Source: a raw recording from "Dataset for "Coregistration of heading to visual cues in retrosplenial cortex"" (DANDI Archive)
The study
The authors image calcium activity in mouse posterior dysgranular retrosplenial cortex, in local excitatory neurons or in incoming axons, to ask how this cortex relates the sense of heading to visual landmarks. Awake mice are head-fixed in a round, air-floated chamber with visual cues on its wall.

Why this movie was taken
It is one of many recordings in the collection, not chosen for what it shows. A motor turns wall and floor around male mouse SKKS080; the wall has one black cue on a noise pattern. This is the first rotation block, lit according to the protocol. Excitatory neurons express GCaMP6s (Emx1-Cre; brighter when calcium rises with firing). Left: two-photon fluorescence, fixed contrast. Right: dF/F against each pixel's 25th percentile in this clip, black -16.4% to white +164.4%. 150 frames, 0.4 s apart (4 raw frames averaged), 0 to 59.6 s, an excerpt (raw frames 184-783 of 1950); timing assumes 10 raw frames/s (the file states about 20). 2.18 µm per pixel. Heading starts at 109 degrees; full turns are completed at 14.0, 27.0, 41.3 and 55.1 s. Cue position was not recorded. Sideways motion was corrected; focus shifts remain, and bleaching is uncorrected. The picture may be rotated or mirrored.

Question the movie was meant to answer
Does the activity of individual neurons vary with heading relative to the chamber, and is any such relation repeated from turn to turn?

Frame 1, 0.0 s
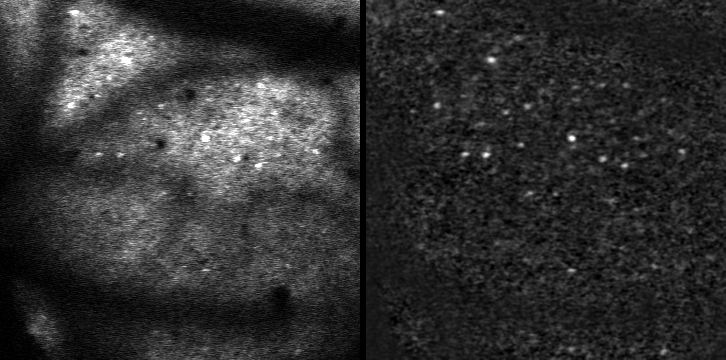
The tissue is posterior dysgranular retrosplenial cortex in an awake, head-fixed mouse. Excitatory neurons here carry GCaMP6s, which brightens when spikes let calcium into the cell. Vessels, probably at the surface, absorb light and cast the broad dark bands that divide the tissue into lit islands; between them lies a haze of labelled dendrites and axons studded with cell bodies.

From other work, retrosplenial cortex receives visual input and head-direction signals from the anterior thalamus, and some of its neurons fire at particular headings or landmark views. Here the motor turns wall and floor together around a still head, so the single cue sweeps across the retina while the vestibular organs register no rotation. A heading-related response would therefore most likely be driven by vision, although the animal's own stepping could contribute. The test is whether a given cell fires at the same chamber angle turn after turn.

At 109 degrees, activity is sparse: about a dozen compact, soma-sized spots stand above their own baselines, scattered across the islands among neighbours that stay quiet, and the neuropil shows no broad rise. GCaMP6s decays over a second or more, so some of these cells may have fired before the clip began. One moment cannot show tuning.

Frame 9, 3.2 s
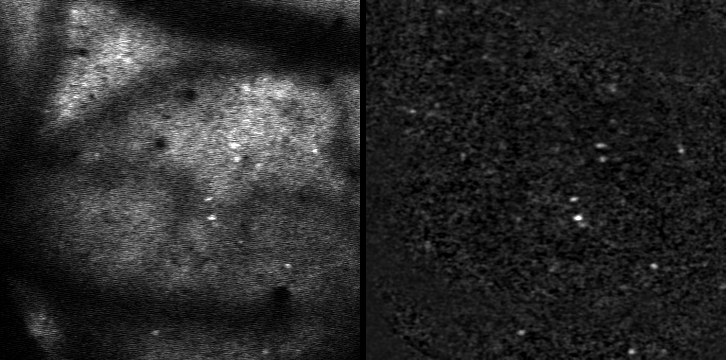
Over roughly the first quarter turn, assuming fairly steady rotation, activity passes from one small set of excitatory neurons to another. The brightest cell at the start, in the large central island, fades within about a second and is gone by 2.8 s, as do most of the other early cells. That suits GCaMP6s clearing calcium after a burst that ended around the clip's start.

As they fade, others rise in stagger: a neuron toward the right of the central island and two nearer the lower edge by 1.2 s, then by 2.0 s its close neighbour and a cell in the dimmer tissue below. This last cell stays bright to 3.2 s, when another just above it joins.

Because cells rise while others fall, a focus shift is an unlikely sole cause. The turnover is what different preferred headings would produce, but spontaneous firing or stepping could do the same; the headings must recur first, from about 14 s.

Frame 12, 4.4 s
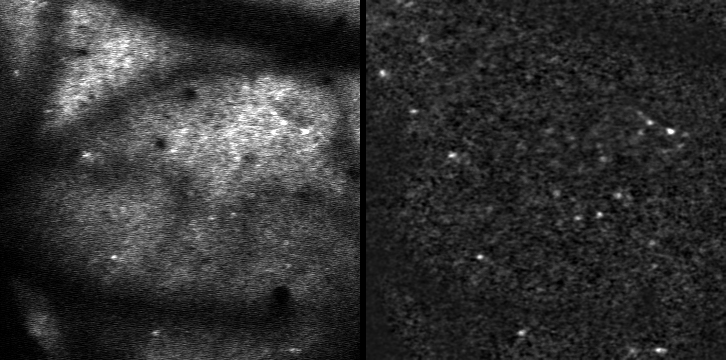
The active set turns over again during about 30 degrees of rotation, if speed is steady. The long-lasting neuron in the dimmer tissue stays bright to 4.0 s, then drops sharply by 4.4 s as the cell just above it nearly vanishes. A neighbour to their right rises at 4.0 s and another, between them, by 4.4 s, while single cells brighten near the left side of the field. A neuron near the lower edge stays active throughout.

At the right of the central island, two spots strengthen together by 4.4 s along a thin oblique line. This is probably calcium in a neurite, perhaps linking a soma to its own process, so they may not be two independent neurons.

Some losses within 0.4 s are quicker than GCaMP6s usually clears calcium, and many cells change together at 4.0–4.4 s. A small focus shift may therefore contribute more than the last note implied. Heading tuning remains untested.

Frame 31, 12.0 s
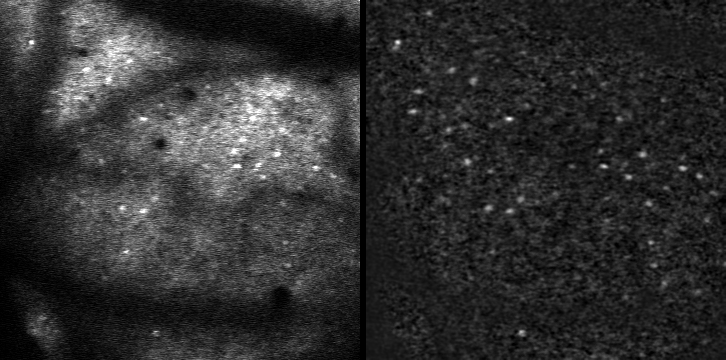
Over roughly another half turn, single excitatory neurons pass through staggered episodes of calcium elevation. At the lower margin of the central island, one cell is faint at 4.4 s, very bright from 4.8 to 5.6 s and then fades only gradually, still detectable at 8.0 s. A soma within the island, bright at 5.6–6.4 s, dims as a close neighbour flares at 6.4–7.6 s; that one fades in turn after 8.0 s. By then much of the activity lies in this island. Later, cells toward the left join: one in the dimmer tissue is bright at 9.6 s and weakens through 12.0 s, while another in the island's left part strengthens. In the sliver of tissue across the vessel from the upper-left island, an isolated neuron rises from 10.8 s, peaks at 11.2 s near 40 degrees and is dimming at 12.0 s. These rises and falls over a second or more suit bursts of spikes reported by GCaMP6s, though slow focus drift could contribute.

The two spots on the oblique line peak together at 4.4–5.2 s and fade together, as a shared neurite would. The lower-edge neuron weakens after 4.4 s but is clear again at 9.6 and 12.0 s, so its activity is not confined to one narrow heading range. The first turn is still incomplete, so repeatable tuning remains untested.

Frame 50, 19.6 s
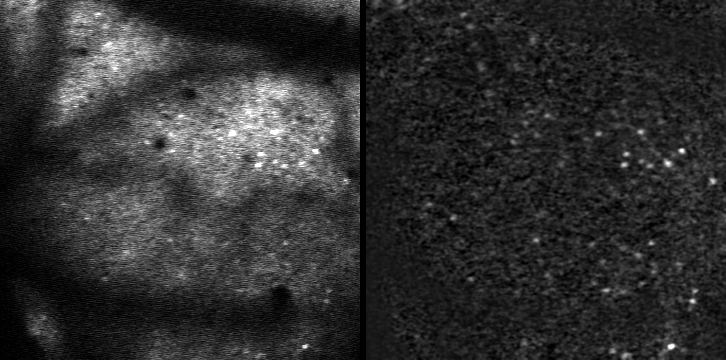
The chamber returns to its starting heading at 14.0 s, and activity keeps passing between small groups of excitatory neurons. The cells in the left dimmer tissue are largely quiet by 13.2 s. A neuron in the central island rises at 12.4 s, stays very bright to about 16.0 s and fades through 17.6 s. It occupies the same place as the brightest island cell of 0 s, so one neuron was active near 110 degrees on both passes. Several upper-left island cells brighten together at 14.4 s, including one that was also bright at 0–0.8 s; a focus shift may contribute to their shared onset.

By 19.6 s activity concentrates at the island's right, with another strong cell at the lower edge. One right-island neuron is bright at 13.2 s, nearly silent at 16.0 s and bright again at 18.4 s, roughly 145 degrees later, which argues against a single narrow heading preference. In contrast, two other cells active at 19.6–20.0 s, one at the island's right and one beyond the lower margin of the right dimmer tissue, also fired at 5.6 s, within about 15 degrees of the same heading.

Two passes make these neurons candidates for heading tuning, but chance repeats are still possible.

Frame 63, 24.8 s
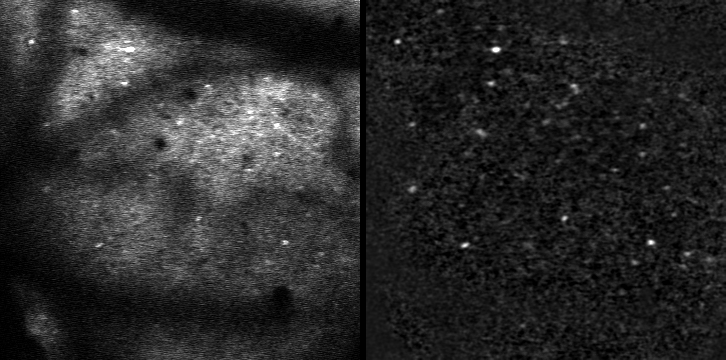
Over about 140 degrees of the second turn, activity leaves the right of the central island and passes to neurons spread across the field. One right-island neuron stays bright to 20.4 s, but by 21.2 s that group is nearly silent, and a cell at the lower border of the dimmer tissue flares and then fades over about two seconds. It showed a weaker rise at 7.2 s, at nearly the same heading. Several island neurons rise by 22.4 s; one of them peaks and fades before another, lower in the island, peaks at 24.0 s. The first is the neuron that was bright near the starting heading, now active well over 100 degrees away, so it is not narrowly tuned. A neuron to the right in the dimmer tissue stays elevated from 23.2 to 24.8 s, which suggests sustained firing.

By 24.8 s cells in the upper-left island and left dimmer tissue are active, and the isolated neuron across the vessel from the upper-left island fires again. It peaked near 40 degrees in the first turn and does so near 45 degrees now, with little activity between: a single-cell repeat at one heading. Many island cells dim together after 24.0 s, so a focus shift may contribute to their loss.

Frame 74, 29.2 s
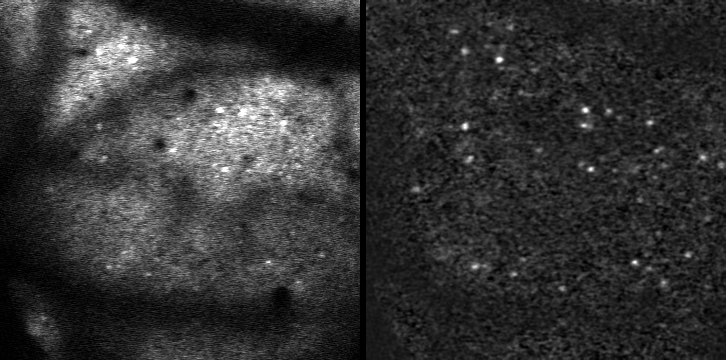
The excitatory population runs through a lull and a new burst as the chamber passes its starting heading at 27.0 s. The upper-left neuron bright at 24.8 s fades over about 1.6 s, and the sustained neuron in the right dimmer tissue weakens after 25.6 s. Few cells are strong at 26.4 s, then activity hands over again: one at the island's upper edge peaks at 27.6 s, while two beside a small dark spot in its left part brighten in succession.

Several spots in an oblique row at the island's right are visible together at 27.2 s. They lie apart from the pair on the thin line at 4.4 s, and they start and end at different times, so they are probably separate neurons. A neuron in the left dimmer tissue remains detectable, with fluctuations, throughout, so it is not narrowly tuned here.

By 29.2 s about ten neurons brighten within 0.8 s, and the surrounding haze lifts slightly. Shared drive from visual input or stepping could synchronize them, but a focus shift is equally plausible. Single neurons also repeat: the second cell beside the dark spot peaks at 28.0 s, near 136 degrees, as it did at 14.8 s, and an upper-left cell that fired at 2.0 and 15.6 s rises again, more weakly, at 29.2 s, all near 165 degrees.

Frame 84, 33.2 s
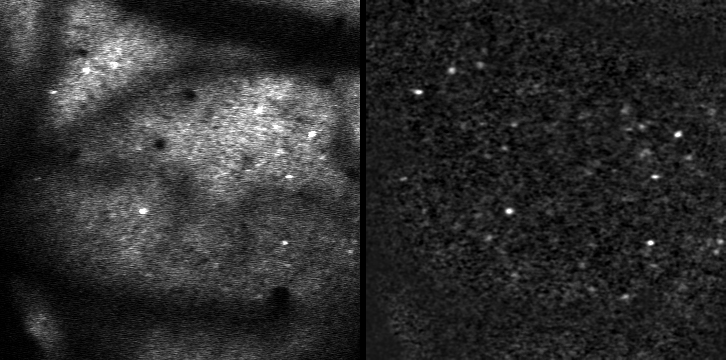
The burst in progress at 29.2 s hands over to new neurons, then contracts to a sparser set as the chamber turns roughly 100 degrees further. By 30.0 s a neighbour has replaced the brightest upper-left cell, while a neuron in the right of the central island climbs to a plateau at 30.0–30.8 s and fades over the next two seconds. It sits where the left spot of the oblique pair at 4.4 s lay, yet its partner stays silent now, so those two were probably separate neurons rather than one shared neurite. The upper-left replacement weakens after about 31.6 s, as calcium left by a spike train would.

A neuron in the left dimmer tissue appears by 32.0 s, strengthens by 32.4 s and stays bright at 33.2 s. Another in the right dimmer tissue climbs in parallel, a right-island cell flares within 0.4 s, and one at the upper-left island's outer edge follows. These opposing changes favour firing, though the abrupt exchange near 30 s may include a focus shift.

This heading matches about 19.6 s, but the strongest right-island cells of that time stay quiet, so the regional echo does not come from the same neurons. The right dimmer-tissue neuron did fire near this heading at 5.2 s and weakly at 19.6 s, but also near 23–55 degrees, so it is not narrowly tuned.

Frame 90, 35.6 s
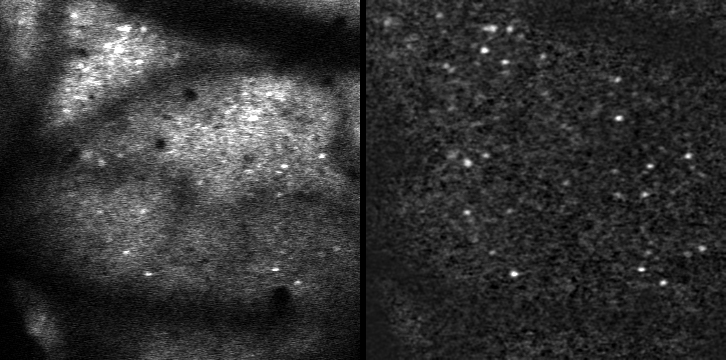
Over roughly another 60 degrees, the active set is largely replaced. The neuron strong in the left dimmer tissue at 33.2 s holds to 33.6 s and then dims over about a second, as GCaMP6s would after spiking stops; the cells at the right of the island and at the upper-left outer edge fade by about 34.0 s. A central-island neuron rises in their place and stays bright to 35.6 s, while several cells at the upper-left island's top edge persist from 34.0 s, suggesting continued firing. In the right dimmer tissue, activity passes cell to cell toward the lower margin.

A neuron at the lower border of the dimmer tissue becomes strong at 34.0 s and is still bright at 35.6 s, as sustained firing would keep it. It is the same neuron that flared at 21.2 s and rose weakly at 7.2 s, so it has now peaked between about 300 and 316 degrees in three successive turns. That is a repeated relation to heading, although a smaller rise at 29.2 s shows it is not exclusive.

At 35.6 s several leftward cells brighten within 0.4 s, which could be shared drive or a focus shift.

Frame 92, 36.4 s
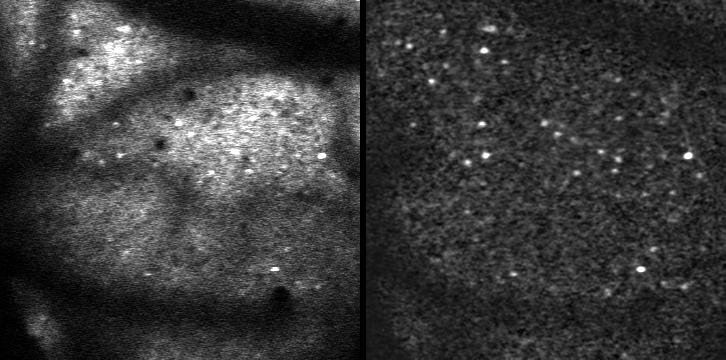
The cortex enters a field-wide surge within about 20 degrees of rotation. Between 35.6 and 36.4 s the neuropil haze climbs by nearly ten per cent of its baseline, and the number of active spots rises by about two thirds. Shared drive, from arousal, stepping or the passing view, could do this; so could a focus shift, since the island's texture also changes.

Single cells stand out from it. A neuron at the right edge of the central island, first clear at 35.6 s, strengthens at 36.0 s and stays very bright at 36.4 s. A thin process extends from it at 36.0 s and is fainter at 36.4 s, probably a dendrite carrying calcium along with the soma. A lower-edge neuron also stays strong while its close neighbour fades, and the cell at the dimmer tissue's lower border drops only by 36.4 s. These staggered, opposing changes favour spiking.

By 36.4 s the central island gains a loose oblique row of weaker spots, some already faint at 36.0 s; they could be several neurons or parts of a shared process. The neuron across the vessel, active at 11–12 and 24–25 s, begins to rise at this somewhat earlier heading.

This heading corresponds to about 8.8 and 22.6 s, when the haze showed no comparable surge.

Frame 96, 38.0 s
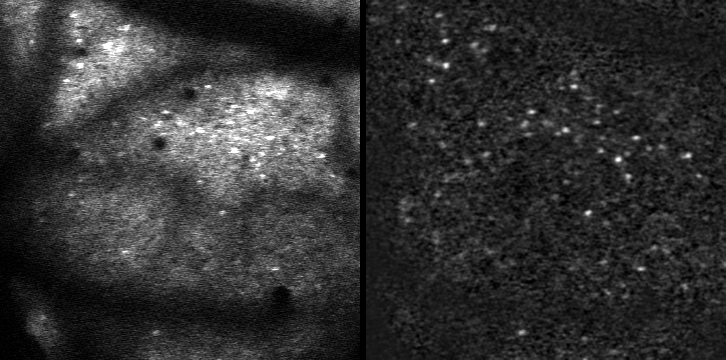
The field-wide surge peaks at 36.8 s and then subsides. The haze stands about 24 per cent above baseline and well over sixty spots are active, the fullest activity yet; by 38.0 s the haze has returned to its level before the surge while many cells outlast it, so part of the synchronized drive, or focus change, lasted only about two seconds. The peak falls near zero degrees, not at the heading of the 29–30 s burst.

Over these 40 degrees the neurons that surged at 36.0–36.4 s wind down as others take over. The right-edge and lower-edge neurons stay bright past 36.8 s, then dim gradually but remain visible at 38.0 s, as GCaMP6s would once firing slows. A neuron in the lower right of the central island strengthens from 36.8 s and holds through 38.0 s, while its neighbour peaks at 36.8–37.2 s and fades. A cell in the dimmer tissue below appears at 37.6 s and brightens further.

Within the oblique row, one spot fades while its close neighbour rises at 37.2–37.6 s, which favours separate neurons over one shared process.

This heading matches about 10.8 and 24.0 s. The lower-island neuron of 24.0 s lies about 25 µm from today's sustained cell, so this is not the same neuron repeating.

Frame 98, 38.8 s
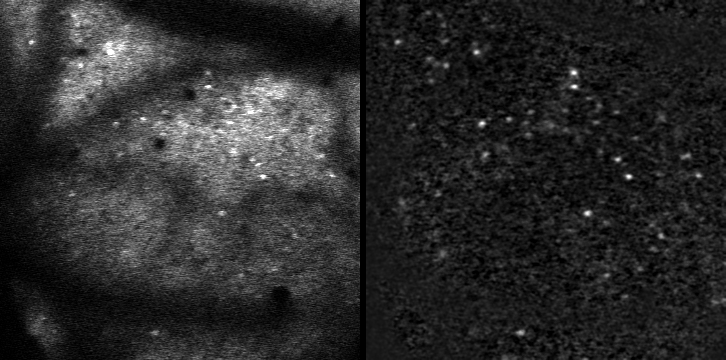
Firing passes to the upper and left parts of the central island over roughly 12–20 degrees of rotation. At the upper edge one neuron was already active at 38.0 s, and its close neighbour climbs from faint to equally bright by 38.8 s; the staggered onset suggests two cells rather than one soma and its process. A neuron in the island's left part strengthens over both steps.

The sustained lower-right neuron now dims while the cell beside it holds or strengthens, and the right-edge neuron keeps declining. The cell in the dimmer tissue below stays bright throughout. In the upper-left island several cells fade as one brightens. These opposing changes favour spiking, though many weak spots and the haze fall together by 38.8 s as the surge ends.

This heading matches about 11.6 and 24.8 s, and identified neurons recur. The one across the vessel from the upper-left island is active again, so it has risen near 40–48 degrees in three successive turns, this time after a first rise about 40 degrees earlier. The first-active upper-edge neuron also rose at 10.8 and 25.2 s, and its neighbour weakly at 11.6 s. Their repeats, while other cells fall, are what heading- or landmark-related firing would give. The left-part neuron is not the one that strengthened by 12.0 s.

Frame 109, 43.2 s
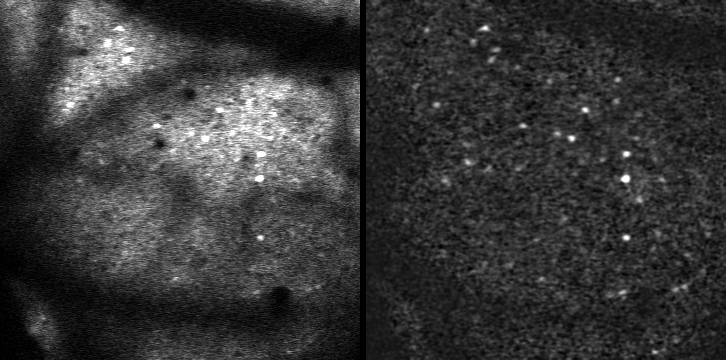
The third turn ends at 41.3 s with a handover of firing that builds into a new burst. The upper-edge pair, the left-part neuron and the lower-right neurons weaken together at 39.6 s, so calcium clearance may be mixed with a focus shift, while one cell in the left dimmer tissue flares and then fades.

In the upper-left island, one neuron stays bright from 40.4 to 41.6 s as neighbours take over in sequence. One of these peaks at 41.6 s, near 121 degrees, as it did at 0.4 and 14.4 s. The central-island neuron of 0 and 14.4 s also returns at 42.4–43.2 s. Both stayed quiet as this heading passed near 28 s and both have fired elsewhere, so their link to heading is real-looking but unreliable.

A right-island neuron strengthens gradually from 40.8 to 43.2 s, which suggests sustained firing. A cell near the right end of the dimmer tissue's lower border is strong at 41.6–42.4 s; it is not the lower-border neuron that fired near 21 and 34 s.

By 43.2 s two more neurons below the right-island cell have brightened within 0.8 s, and the haze lifts sharply. This heading matches about 29.2 s, close to an earlier burst, but the larger surge at 36.8 s came near zero degrees, so such surges are not tied to one heading.

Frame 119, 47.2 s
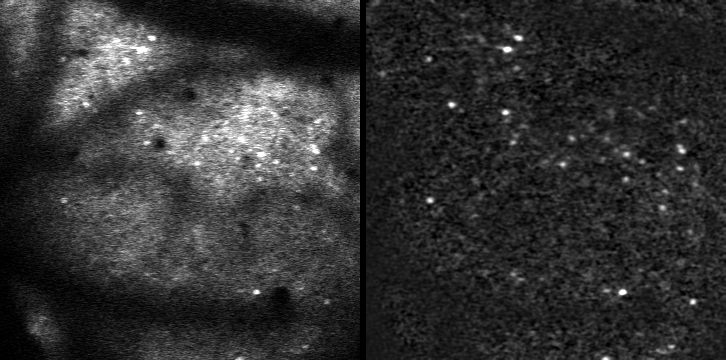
The burst building at 43.2 s peaks and then gives way to sparser firing over roughly 105 degrees of rotation. At 44.0–44.4 s many weak spots join and the haze stands about 22 per cent above baseline, nearly matching the surge at 36.8 s but almost half a turn away in heading, as brief shared drive or a focus shift would produce; a lower-border neuron flares then and fades. By 46.0 s most of this has gone, yet two neurons in the right of the central island stay bright. The lower one led at 43.2 s and declines first, while the upper holds to 46.4 s, so they probably fire separately. Two cells beside the small dark spot are bright from 45.2 to 46.4 s; only one of them belonged to the pair active near 28 s, and it recurs at a different heading.

By 47.2 s these cells weaken together as several leftward neurons appear, so focus may contribute. This heading matches about 19.6 s, and several neurons repeat. The lower-edge cell of 19.6 s is active again, as is a smaller one below the central island. A third, beyond the lower margin of the right dimmer tissue, fired within about 12 degrees of this heading at 5.6, 19.6 and now 47.2 s, though it stayed silent at this point of the third turn. The right-edge island neuron also returns, but it fires at several other headings.

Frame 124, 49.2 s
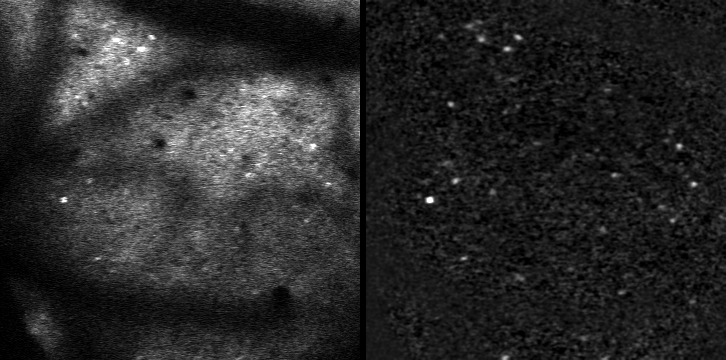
Firing thins across the central island while a few neurons elsewhere hold or take over, during about 60 degrees of rotation. Most island cells fade by 48.0 s, and the lower-edge neuron and the upper-left pair dim stepwise through 49.2 s, consistent with calcium clearing as spiking slows. In contrast, the neuron in the left dimmer tissue reaches full brightness by 47.6 s and remains the strongest cell at 49.2 s. A cell below the right-edge neuron climbs to 48.8 s, and others appear at the upper-left island's top edge. These opposing changes favour firing, though the final dimming of haze and many cells may include a focus shift.

This heading matches about 21.4 and 35.2 s. Top-edge cells were also active near 35 s, a regional echo. The left dimmer-tissue neuron is not the one seen at 32.0–33.6 s, which lay well to its right. The lower-border neuron that fired strongly at 21.2 and 34.0–35.6 s rises again at 47.2–47.6 s, near 280–290 degrees, but only weakly and briefly. It has thus risen near this part of every turn so far, with very different strength, as a heading-related cell with variable response might.

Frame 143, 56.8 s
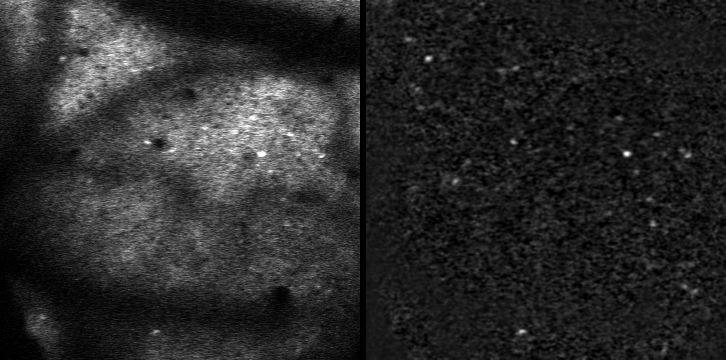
Firing moves from the left and upper-left tissue to the central island over roughly 185 degrees, with the fourth turn ending at 55.1 s. The left dimmer-tissue neuron stays bright to about 51.2 s, then weakens, while two upper-left neurons strengthen at 50.4 s. The lower-border neuron, weak at 47.6 s, fires strongly at 50.8–51.6 s, near 11–23 degrees; its main burst in this turn comes about 70 degrees later than in the two turns before, which loosens its tuning.

At 52.4 s the isolated neuron across the vessel from the upper-left island flares, near 34 degrees, and is already fading by 53.6 s. It has now fired close to this heading in all four turns and stayed nearly silent otherwise, apart from an early rise in the third. One of the upper-edge pair also returns at 52.4 s. Nearly all upper-left cells are silent by 52.8 s, so a focus shift may add to calcium clearance there.

In the central island, one neuron stays bright from 52.8 to 54.4 s and is gone by 55.6 s, as two close neighbours stand out. They too yield to a cell farther right by 56.8 s. This local exchange favours separate firing cells.

This heading matches about 29.1 and 43.0 s, when bursts were building, yet activity is now sparse and the haze is not raised: the bursts do not repeat with heading, whereas some single neurons do.

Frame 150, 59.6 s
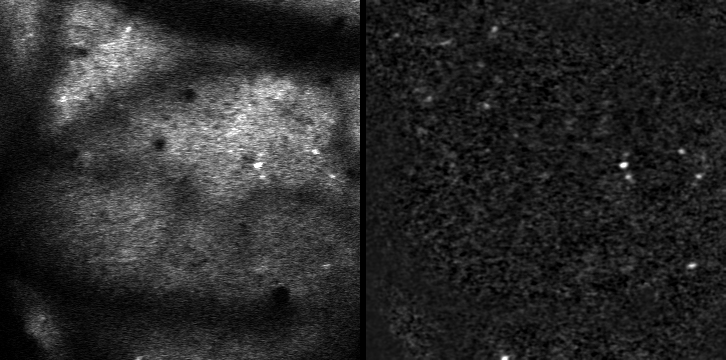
Firing passes between close neighbours in the right half of the central island over the last 75 degrees or so of the excerpt. The neuron bright at 56.8 s stays strong to 57.6 s, then fades through 59.2 s, as GCaMP6s clears calcium. A cell below it strengthens by 58.8 s, and one lying between them jumps from faint to dominant at 59.6 s. That cell also fired near this heading at 18.4 s and more weakly at 46.0 s, but at 0 and 29.6 s too. At the lower edge, one neuron fades as another takes over from 57.6 s, and a cell in the right dimmer tissue rises by 59.2 s. These opposing changes favour spiking over a focus shift.

At the island's right edge, two spots on a thin oblique line are bright together at 58.4 s and dim by 59.6 s. They lie about 50 µm or more from the pair of 4.4 s, so they are not that structure returning, and the brighter one rises first and has often fired without the other, which suggests separate neurons.

Neuronal activity clearly varies during rotation. Most cells fire at several headings or only once, but a minority repeat: the neuron across the vessel from the upper-left island fired near 35–50 degrees in all four turns. With so few turns of nearly equal length, a rhythm in time unrelated to heading remains possible.

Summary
Retrosplenial excitatory neurons signal calcium entry through GCaMP6s, which brightens with spiking and dims over a second or more. The chamber turned around a still head, so any heading signal probably reached them through vision, possibly mixed with the animal's own stepping.

Activity was mostly sparse, and firing passed between small, changing sets of neurons. A dozen or so cells stood out at 0 s, and the right of the central island dominated at 19.6 s. Two field-wide surges, with haze 22–24% above baseline and more than sixty active spots, peaked at 36.8 s and 44.0–44.4 s; a smaller one came at 29.2–30.4 s. At 59.6 s only a few cells were strong. Some neurons stayed bright for seconds, such as the left dimmer-tissue cell from 47 to 51 s, while others flared briefly.

Neighbours often changed in opposite directions, which favours spiking over focus drift. Drift remains a plausible contributor where many cells changed within 0.4 s.

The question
Yes, for a minority of neurons. The clearest lies across the vessel from the upper-left island: it peaked at 11.2, 24.8, 39.2 and 52.4 s, between about 34 and 48 degrees in all four turns, with one early rise at 36.4 s and little else. Others repeated less completely. A cell beyond the right dimmer tissue's lower margin fired at 266–278 degrees in three of four turns; one beside the small dark spot peaked at 136 degrees in the second and third turns; the upper-edge pair fired between about 30 and 55 degrees, one or both cells in each turn. The lower-border neuron rose near 285–316 degrees in every turn, but its strongest burst in the fourth came at 11–23 degrees.

Across about 300 spots, 22 had similar heading profiles from turn to turn, against about 4 expected when the turns are rotated relative to one another, and whole-population patterns resembled each other most after whole turns. The texture of inactive tissue showed no such return, so focus alone is an unlikely cause. Most cells were not reliably tuned: many fired at several headings or once. The surges were not heading-locked, peaking near 3 and 200 degrees.

Four turns of nearly equal length cannot fully separate heading from a rhythm of about 14 s, nor vision from stepping. In another one-cue recording from this mouse, with just over two turns, whole-turn recurrence was not evident.

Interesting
1. Two neurons, in the upper-left and central islands, were active together at 0, 14.4 and about 42 s, near 110–160 degrees, but not at 28 s, and each also fired elsewhere. They might form an ensemble whose recruitment depends on heading and on state. Confidence is low. Test with longer recordings, time-shuffled correlations and pupil measurement.

2. The surges at 36.8 and 44 s, at nearly opposite headings, could reflect arousal or stepping rather than the view. Confidence is low to moderate. Test by recording pupil and locomotion alongside a calcium-insensitive red marker that reports focus.

3. Paired spots on thin oblique lines at 4.4 and 58.4 s looked like neurites, but they are different structures, and one spot of each pair also fires without its partner, so each pair is probably two neurons. A faint curved line in the right dimmer tissue at 43.2 s may still be a neurite. Confidence is moderate. Test with sparse labelling and structural stacks.

